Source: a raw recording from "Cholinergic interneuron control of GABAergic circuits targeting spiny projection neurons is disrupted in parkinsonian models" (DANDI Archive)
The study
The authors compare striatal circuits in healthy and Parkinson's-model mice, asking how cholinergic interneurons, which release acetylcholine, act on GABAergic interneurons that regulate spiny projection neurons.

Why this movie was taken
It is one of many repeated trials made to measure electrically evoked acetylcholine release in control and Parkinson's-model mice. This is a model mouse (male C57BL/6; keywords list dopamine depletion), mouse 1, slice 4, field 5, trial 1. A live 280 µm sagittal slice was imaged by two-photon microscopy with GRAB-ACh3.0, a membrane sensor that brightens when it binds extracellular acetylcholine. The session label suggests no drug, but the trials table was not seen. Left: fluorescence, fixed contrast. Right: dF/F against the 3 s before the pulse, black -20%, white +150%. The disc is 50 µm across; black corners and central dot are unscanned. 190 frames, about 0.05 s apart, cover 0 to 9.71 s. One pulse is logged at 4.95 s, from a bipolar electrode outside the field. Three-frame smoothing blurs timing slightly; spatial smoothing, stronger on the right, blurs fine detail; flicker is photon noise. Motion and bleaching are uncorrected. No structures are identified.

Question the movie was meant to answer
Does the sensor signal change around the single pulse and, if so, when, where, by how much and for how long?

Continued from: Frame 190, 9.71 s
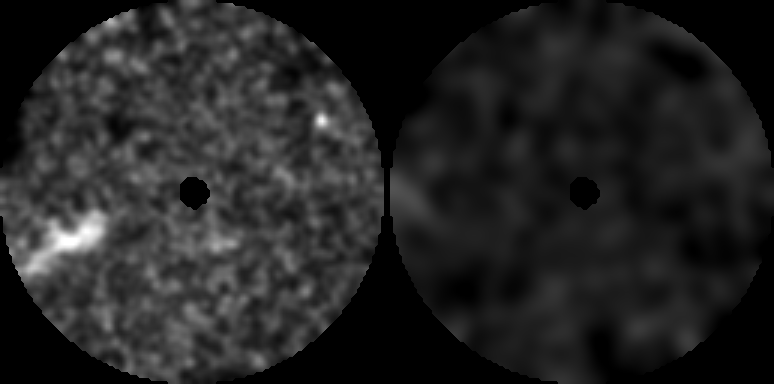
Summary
Cholinergic interneurons fill the striatum with dense axons whose varicosities release acetylcholine, which acetylcholinesterase quickly breaks down. GRAB-ACh3.0 reports the resulting balance at nearby membranes. From 0.00 to about 4.83 s no synchronized release occurred; the field only dimmed by about 5%, probably from bleaching, as in other recordings of the study. Brightening at 4.88 and 4.93 s slightly preceded the logged 4.95 s pulse because smoothing mixed in later scans. It began at the centre, as in control recordings, so that order reflects scanning, not transmitter spreading outward. By 4.98 s acetylcholine was raised across most of the neuropil, and the signal peaked near 5.03 s. So wide and fast a rise suggests that many axons fired together and released from scattered varicosities.

Clearance dominated from 5.09 s. The signal lost half its height in about 0.2 s, two-thirds by 5.29 s, and averaged about 4% above baseline at 5.65 s. A faint tail, strongest toward the lower left, faded by about 7 s. Acetylcholinesterase probably ended the transient, since slowing the enzyme prolongs this sensor's signal in other striatal slices [PMC13449880]; sensor unbinding may shape the tail. No comparable second release or clear undershoot appeared through 9.71 s.

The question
Yes, the sensor signal changes around the pulse, and this movie shows it clearly for one trial. The apparent rise runs from 4.88–4.93 s to a peak near 5.03 s, with true onset during the scan that contains the pulse. The field averaged about 48% above baseline at the peak; much of the lower neuropil reached roughly 50–80% and the lower right edge up to about 120%, while the upper neuropil averaged about 27% and the sensor-rich process about 23%. The main transient lasted about 0.7 s, with a tail of a few percent for another 1–2 s. Onset within one scan and the exact peak are blurred by smoothing. Two control trials peaked at about 72–77% and another field of this same slice at about 90%, so variation between fields alone prevents any conclusion about dopamine depletion.

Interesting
1. The upper neuropil responded less than half as much as the lower neuropil, even where resting sensor light was similar. Both lost signal at nearly the same relative rate, so faster clearance is an unlikely cause; fewer active varicosities, fewer recruited axons or less responsive sensor remain. I am fairly sure of the difference, but not of its cause. Repeated trials, a saturating agonist to calibrate the sensor, and later staining for the vesicular acetylcholine transporter in the same field would help.

2. The sensor-rich process responded weakly in relative terms, yet added nearly as much light as the neuropil beside it. Its extra brightness is therefore probably unresponsive, either intracellular sensor or autofluorescence, and weak local release need not be invoked. Confidence is moderate, because spatial smoothing blurs the process with its surroundings. Saturating agonist and imaging sensor-free tissue would test this.

3. No broad dip followed the transient, although these interneurons can pause after activation. They may not have paused, tonic acetylcholine may be too low, or the faint tail may hide the dip. Confidence is low. Simultaneous cell-attached recordings would detect a pause, and a muscarinic antagonist that blocks the sensor would estimate its tonic signal.

